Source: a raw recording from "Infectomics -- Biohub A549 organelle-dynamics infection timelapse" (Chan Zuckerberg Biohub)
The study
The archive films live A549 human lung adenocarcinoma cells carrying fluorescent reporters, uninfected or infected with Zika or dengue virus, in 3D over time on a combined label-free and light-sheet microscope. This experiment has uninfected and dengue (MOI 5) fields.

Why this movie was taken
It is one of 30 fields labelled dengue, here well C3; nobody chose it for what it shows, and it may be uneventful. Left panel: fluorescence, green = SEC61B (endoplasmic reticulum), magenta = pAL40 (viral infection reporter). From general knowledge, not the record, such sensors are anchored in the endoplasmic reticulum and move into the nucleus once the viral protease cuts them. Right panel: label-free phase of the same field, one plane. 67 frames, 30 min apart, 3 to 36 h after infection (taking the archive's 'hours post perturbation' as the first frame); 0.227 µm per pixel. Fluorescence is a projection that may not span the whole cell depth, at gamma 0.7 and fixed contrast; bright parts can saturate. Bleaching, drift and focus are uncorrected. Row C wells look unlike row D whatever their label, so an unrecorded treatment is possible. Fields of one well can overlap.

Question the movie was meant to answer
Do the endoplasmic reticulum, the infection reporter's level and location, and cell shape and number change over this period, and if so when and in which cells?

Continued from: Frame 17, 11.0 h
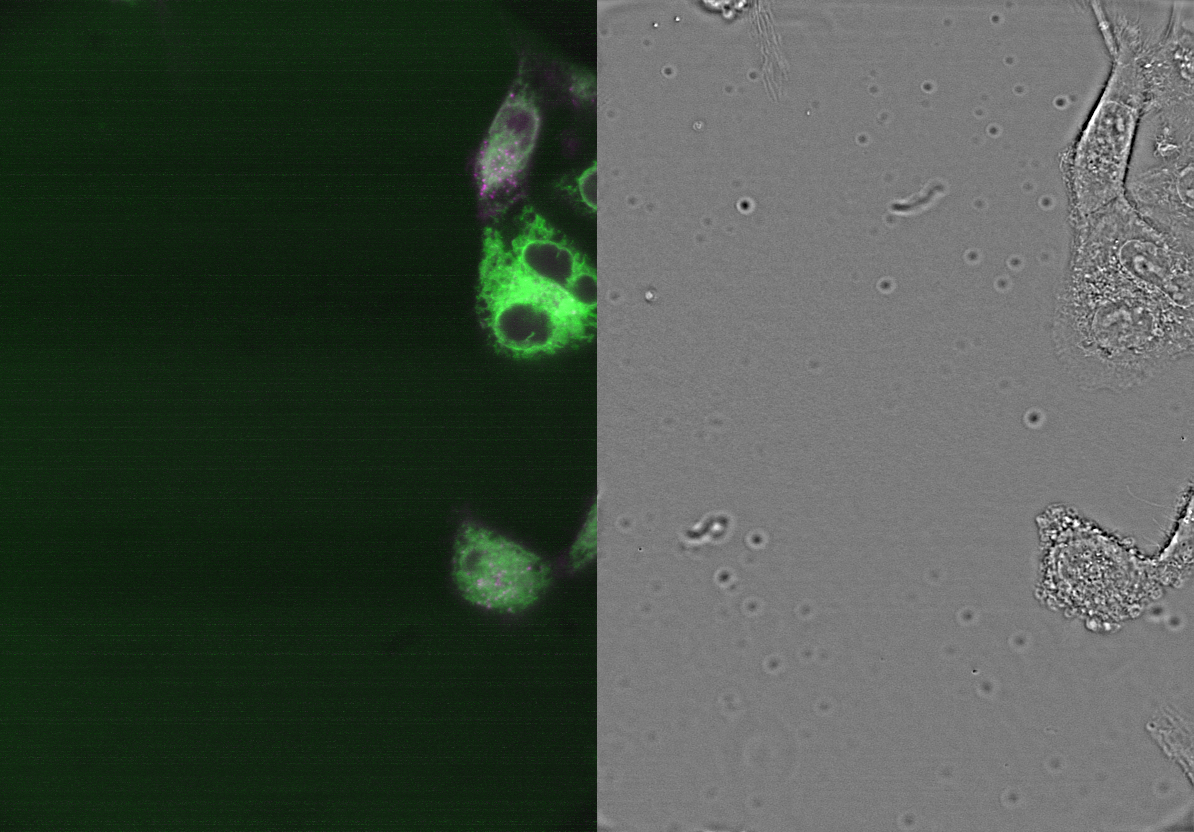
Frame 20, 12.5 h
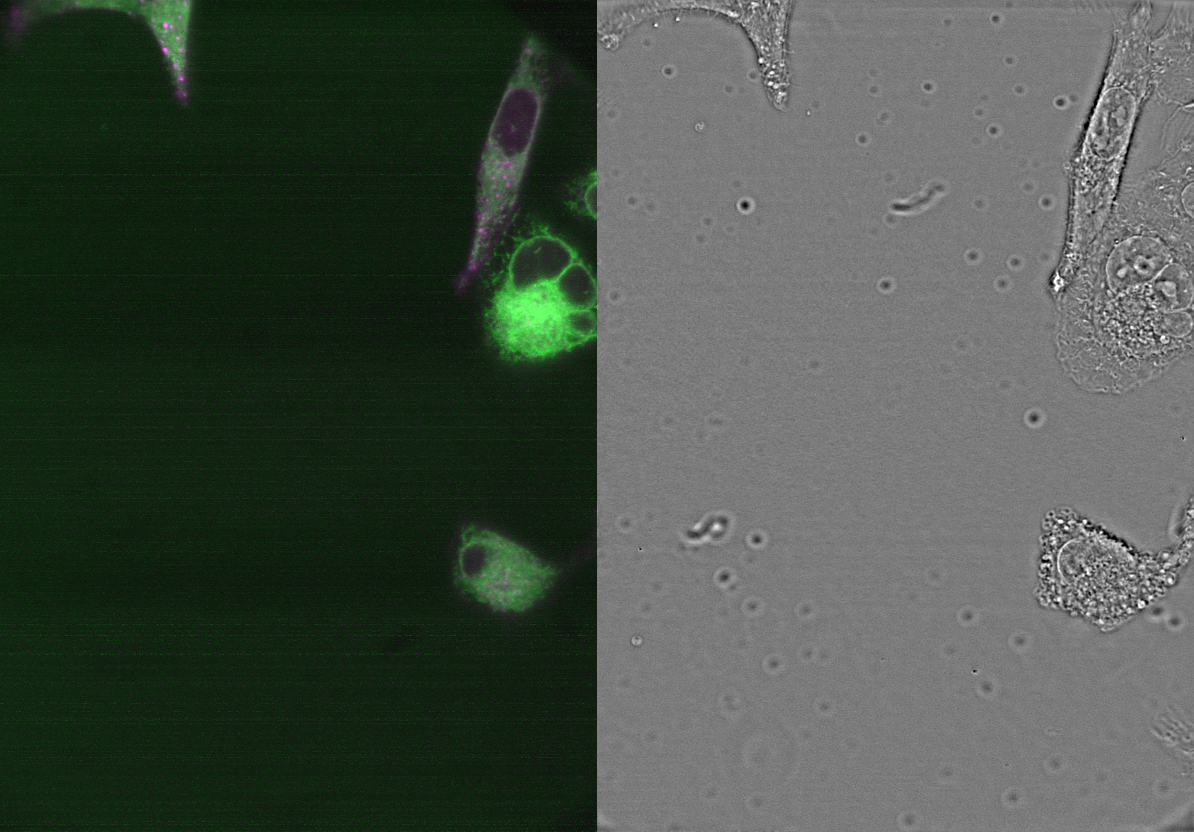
The dim daughter has completed division while the bright cell probably has not. The midbody-like bridge of the dim pair is last seen at 11.5 h and gone by 12 h, about 2.5 h after they formed, so abscission has probably occurred. The daughter in view then stretches into a spindle, extending a reporter-rich, ER-poor process past the bright cell. Its nucleus enlarges several-fold between 10 h and 12.5 h, as nuclei do when chromatin decondenses and import resumes, and so stands out as an even pAL40 haze. That haze is no brighter than at 10-11 h and stays below the cytoplasm, so nuclear growth and less overlying ER explain it better than viral protease release.

The bright cell now looks like one cell with several nuclei, so failed or reversed cytokinesis has become likelier than two overlapping daughters. One nucleus folds by 11.5 h, then the nuclei press together at one side of a single dense SEC61B mass by 12 h, inside one broad lamella without a visible border. Microtubule motors gathering ER around shared centrosomes and moving the nuclei could do this. Extra dark spaces of unequal size suggest lobed or additional nuclei, though a neighbour at the edge could contribute. Dengue need not be involved.

The upper process re-extended by 11.5 h, so its retraction was temporary. The small cell keeps blebbing around an intact, reporter-poor nucleus.

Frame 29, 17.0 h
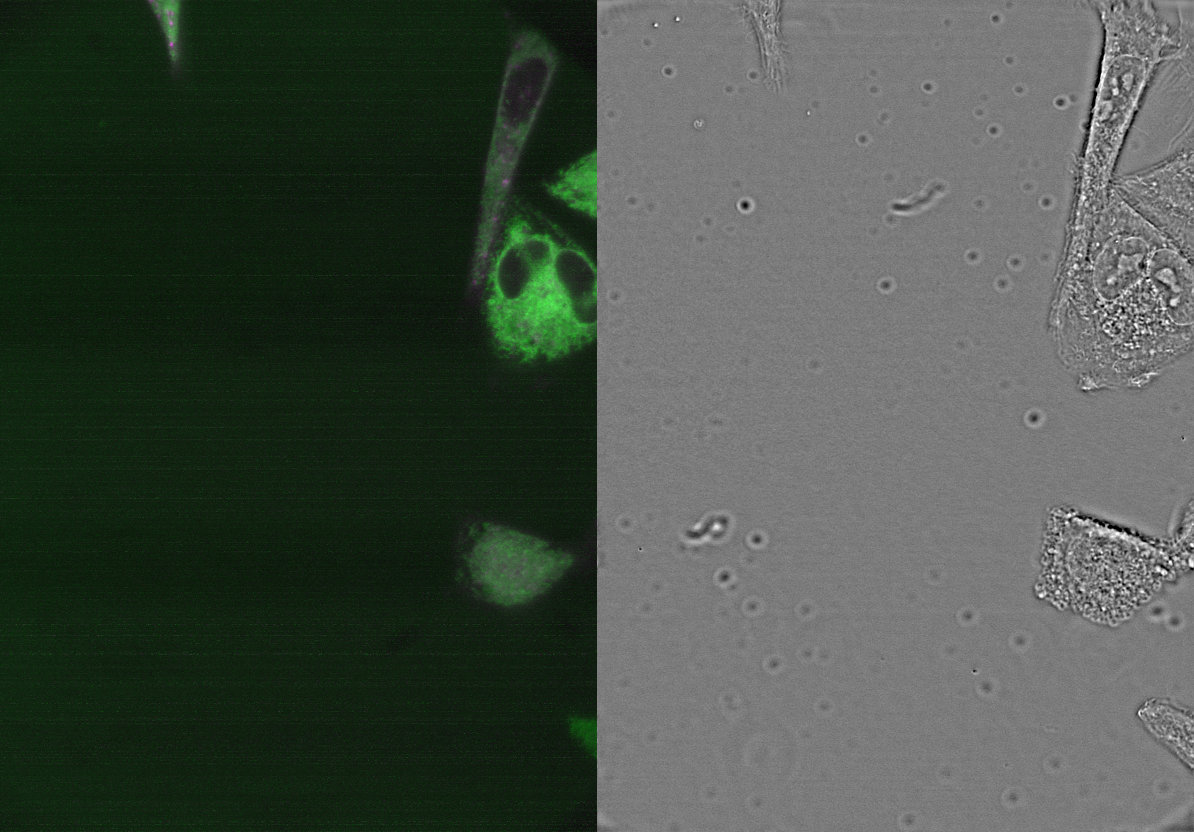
The bright cell keeps several nuclei moving together inside one shared ER mass for over four hours, which strengthens the case for failed cytokinesis. The nuclear profiles change from three to two pressed flat against each other by 15 h, then to three again, so lobes are probably sliding over one another or folding rather than dividing. Its SEC61B mass loosens from a nearly saturated block into a coarser network spread toward the margin. Post-mitotic respreading would explain this, although bleaching or focus may contribute and no dengue-specific ER structure is resolved.

The dim upper cell extends along the bright cell's flank until about 15.5 h, then its reporter-rich tip fades and draws back. Its nuclear pAL40 haze falls to about half while the cytoplasmic signal falls in step, the pattern expected from bleaching or dilution and the opposite of reporter released into the nucleus.

The separate upper process withdraws by 14 h, leaving a narrow tip with fine fibres. Two ER-bright neighbours enter the open space. The small cell still blebs; its nucleus vanishes and reappears in SEC61B while its phase outline persists, pointing to focus.

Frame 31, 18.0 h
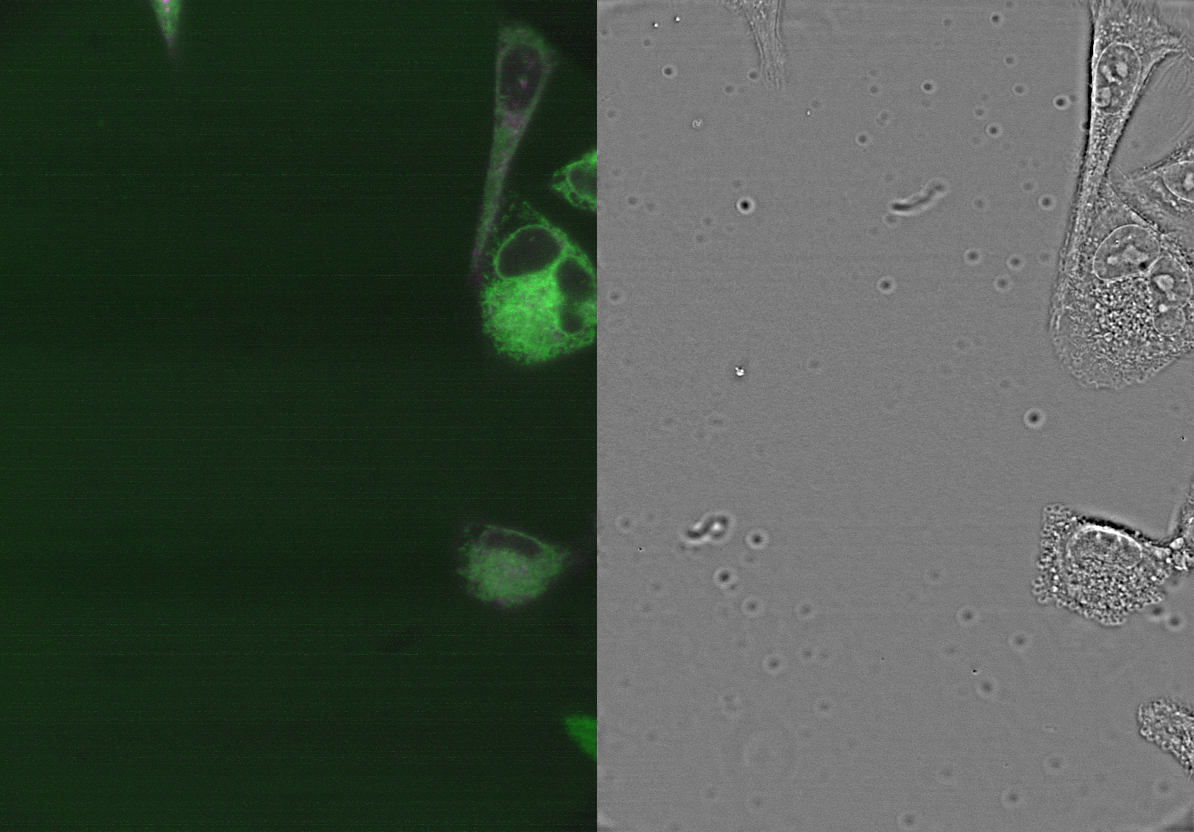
The bright cell is mainly repositioning its nuclei, still without a nuclear pAL40 rise. The two profiles separated by an ER-filled cleft at 17 h open into one large oval by 17.5 h, so they were probably lobes of one nucleus, and counting profiles overstates nuclear number. Meanwhile, SEC61B cuts across the neighbouring nuclear region, leaving a small extra profile that could be a lobe or a micronucleus. Several nuclei remain likely. Dense ER and granular organelles now lie together between the nuclei and the free edge, consistent with microtubule-based polarisation, while the ER-poor lamella loses its ruffles.

The dim cell stays stretched, with reporter concentrated beside a still-dark nucleus. In the small cell, blebs swell at one corner at 17.5 h and subside by 18 h; its nucleus reappears in SEC61B as a reporter-poor crescent, again arguing against nuclear release. The lower neighbour's smooth tip has become knobbly, probably through contraction or blebbing, and cannot be linked to infection.

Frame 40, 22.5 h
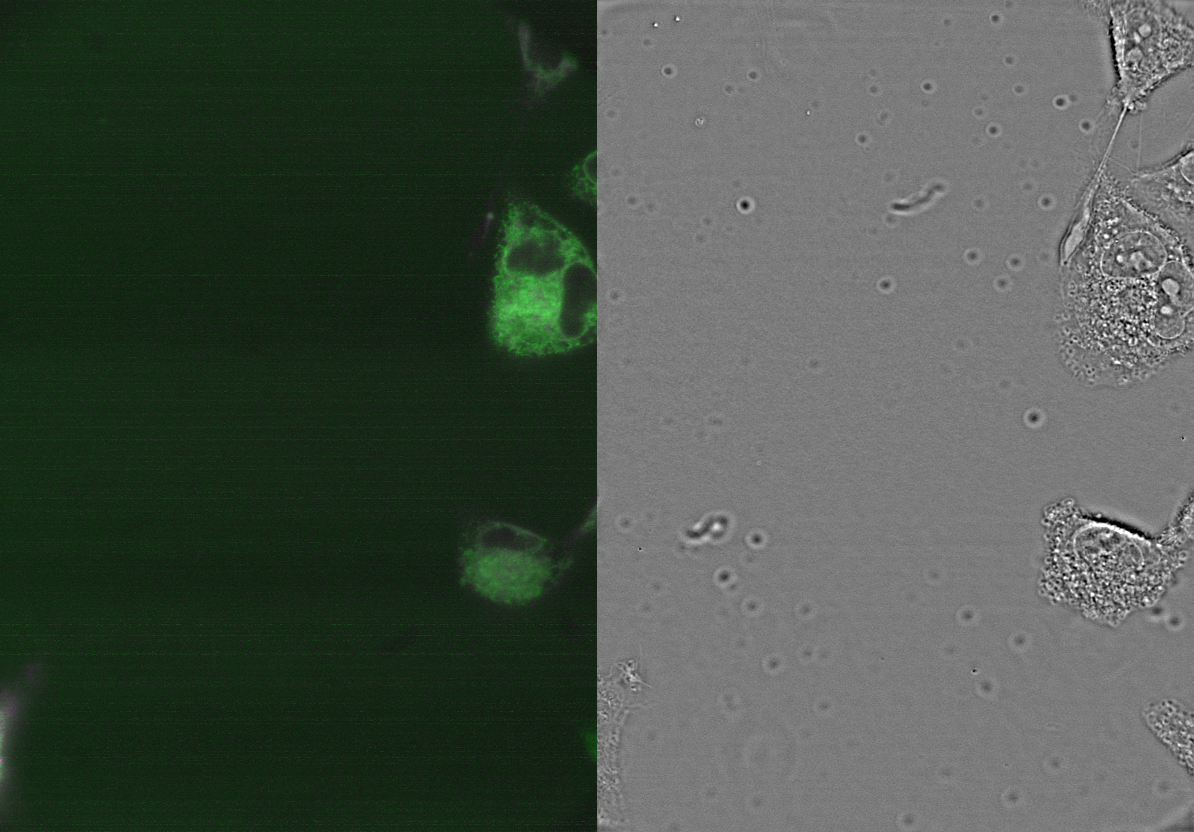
The dim upper cell is pulling its body away while its long process stays anchored beside the bright cell. Its broad process tapers through 20 h and becomes a thin tether by 21-22 h, ending in a thick, elongated swelling with faint pAL40 but almost no SEC61B. Actomyosin contraction has probably drawn the ER and cytoplasm back faster than the distal adhesions release. The nucleus remains dark for the reporter while it is in view.

The bright cell now most likely has two nuclei. The small extra profile joins its neighbour as one bean-shaped nucleus at 19 h, is crossed by ER again at 19.5 and 20.5 h, and rejoins each time within one phase outline, so my micronucleus suggestion looks unlikely. SEC61B haze over the other nucleus at 22.5 h is probably overlying ER or focus; the reporter shows no matching rise.

The separate upper process has withdrawn, and a reporter-rich cell enters at the opposite edge by 22 h, but its nucleus is not visible. The small cell still blebs, with a reporter-poor nucleus.

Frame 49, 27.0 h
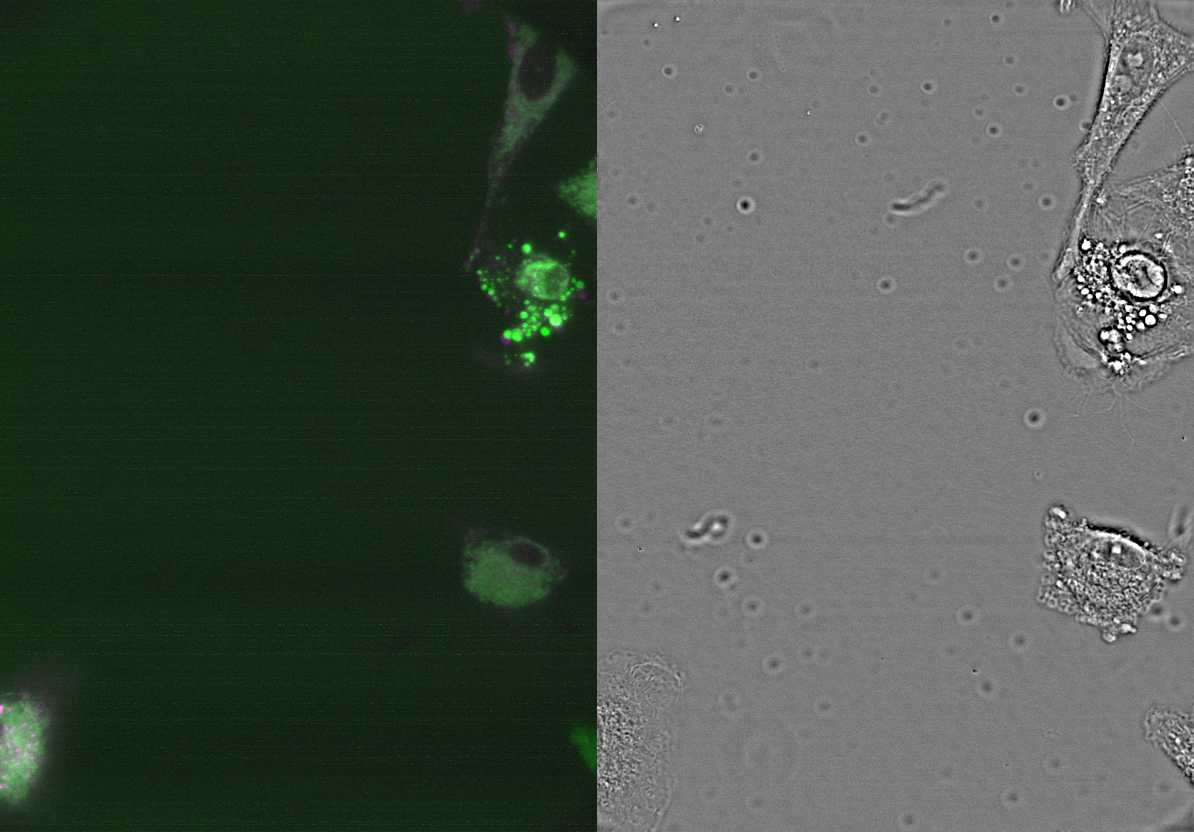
The bright cell has died, probably by apoptosis. It is still spread at 24.5 h, but by 25 h it has contracted and its surface bulges into large, SEC61B-filled blebs. By 26-27 h it has broken into bright rounded bodies around one compact, round, probably nuclear remnant. Caspase-driven actomyosin contraction typically does this, and SEC61B held inside discrete bodies argues against immediate lysis. Two ER-rimmed nuclei at 25 h support a binucleate cell. A thin sheet and fibres remain around the debris, either leftover adhesions or a neighbour spreading beneath.

Neither nucleus gained clear pAL40 beforehand, so dengue is not shown as the cause. Failed division, phototoxic stress or reporter-silent infection remain possible.

The dim cell's tether is gone by 24 h, and the swelling left beside the dying cell rounds up, as a severed piece of cytoplasm would. A new process reaches that site by 26.5 h, and the dim cell's nucleus stays dark for pAL40. The small cell still blebs, with a reporter-poor nucleus. The reporter-rich cell entering opposite shows granular ER and pAL40 puncta but no resolvable nucleus.

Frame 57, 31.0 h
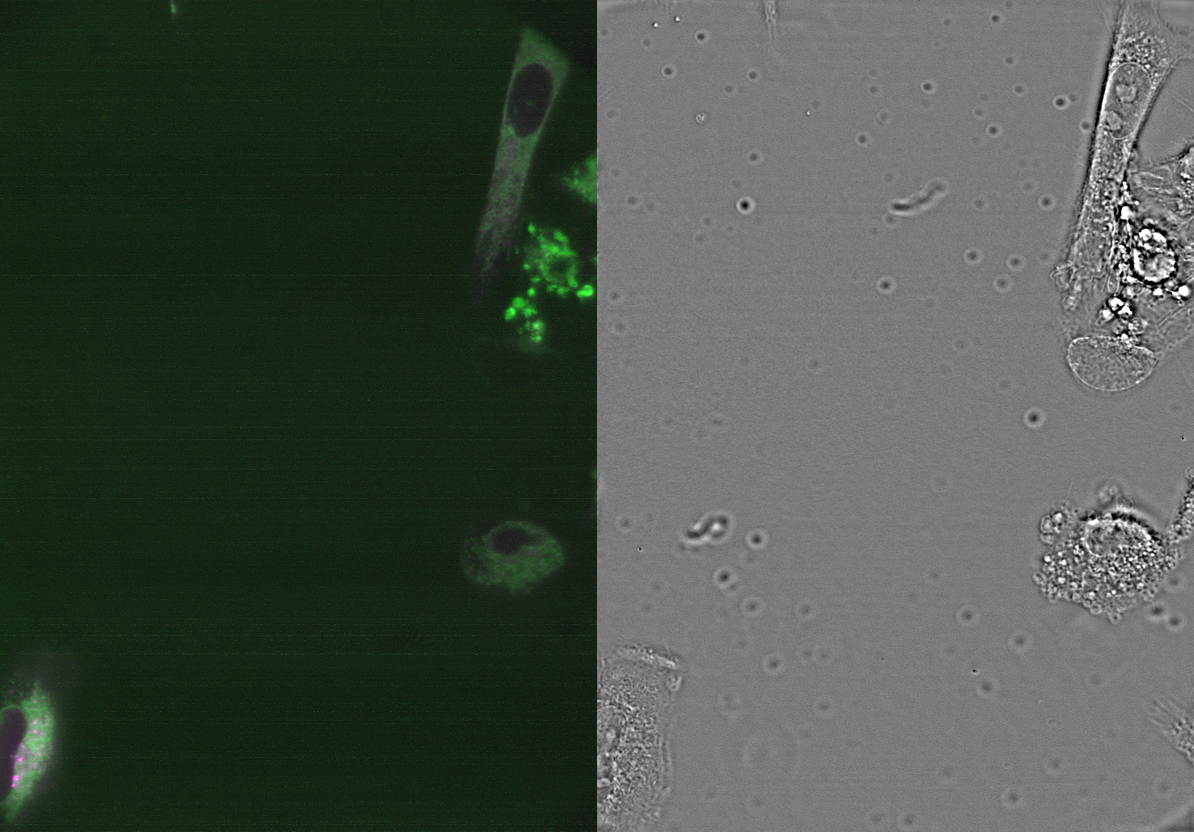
The dead cell is probably passing from apoptosis into secondary necrosis, as often happens when no phagocyte clears the remains. By 28.5 h its thin sheet has given way to one smooth, balloon-like blister almost empty of SEC61B, which persists and looks more granular by 31 h. Water entry through failing membrane could inflate it. This makes a living neighbour beneath less likely, at least there. The SEC61B-filled bodies thin out and clump around the remnant.

The reporter-rich cell at the opposite edge probably divides. It shows an ER-rimmed nucleus at 27.5 h, rounds up by 28 h with radial retraction fibres, then respreads by 28.5 h with an irregular nuclear space that is a clean oval at 29 h. A sister would lie out of view, so a brief loss of adhesion is the alternative. Its nuclear pAL40 is higher than in other nuclei, but it was so before rounding, falls by about a third by 31 h and never approaches the cytoplasmic level. High expression therefore explains it better than viral protease release.

The dim cell fills its thin process with ER by 29 h, becoming a broad column beside the debris; its nucleus stays dark. The small cell becomes more vesicular, which may mean stress; its SEC61B keeps the gradual decline seen since the start, so bleaching probably explains the dimming.

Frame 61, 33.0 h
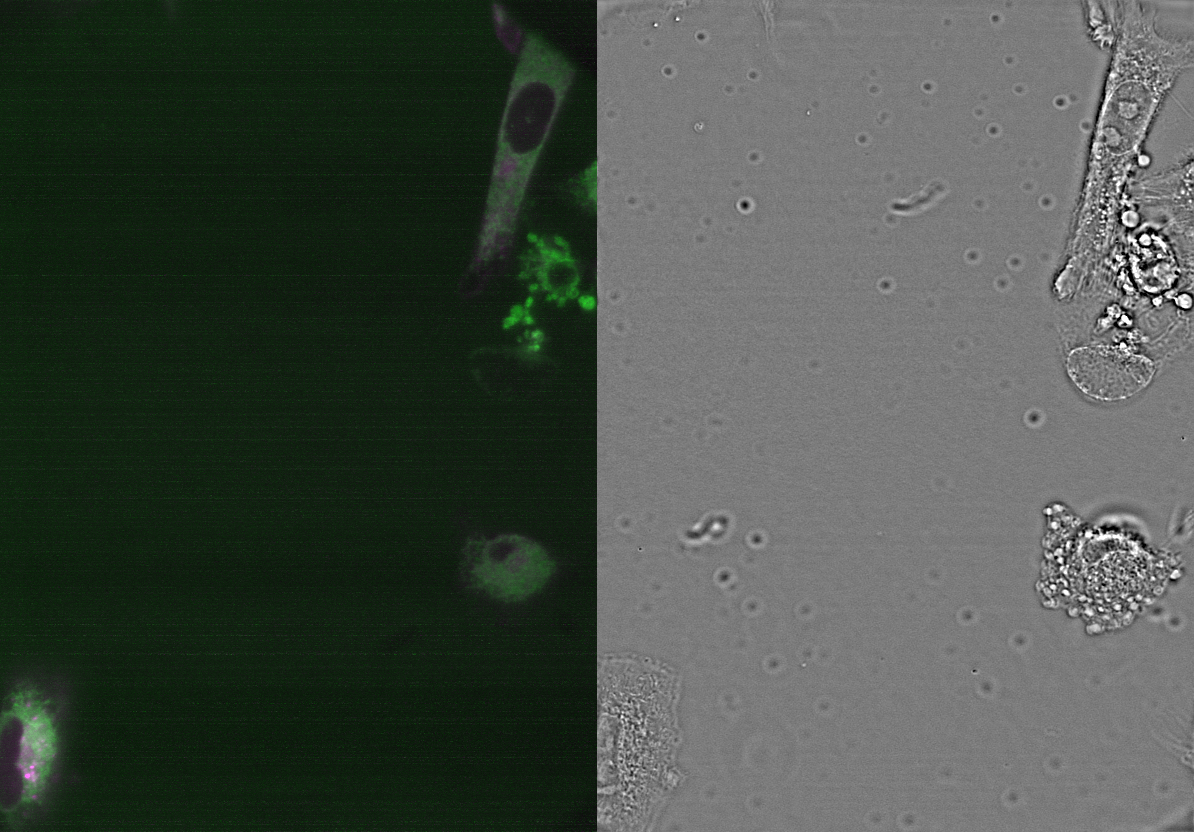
The dim upper cell is remodelling its leading end beside the debris while its body stays stretched. Its broad front narrows into a rounded, knob-like tip by 32.5-33 h, but the tip shifts by only about 2 µm, so the cell is stalled rather than withdrawing. pAL40 still reaches about 7 µm beyond most of the SEC61B, as at its earlier tips. Reporter collects in a patch beside the nucleus, probably secretory or lysosomal membranes near the centrosome, while the nucleus stays dark, so there is no sign of protease release. A separate reporter-rich, ER-poor process comes alongside from 31.5 h and is ruffled by 33 h; whether it is a neighbour's is unclear.

The dead cell changes little: its blister keeps a faint SEC61B rim, so some ER membrane may line it, and the bodies around the remnant have not been cleared.

The reporter-rich cell opposite keeps a nuclear haze near a quarter of its cytoplasmic level, without a rise, which favours high baseline expression over ongoing release. Its edge blebs briefly at 32 h. In the small cell, ER covers more of the nucleus by 33 h, again without matching reporter gain.

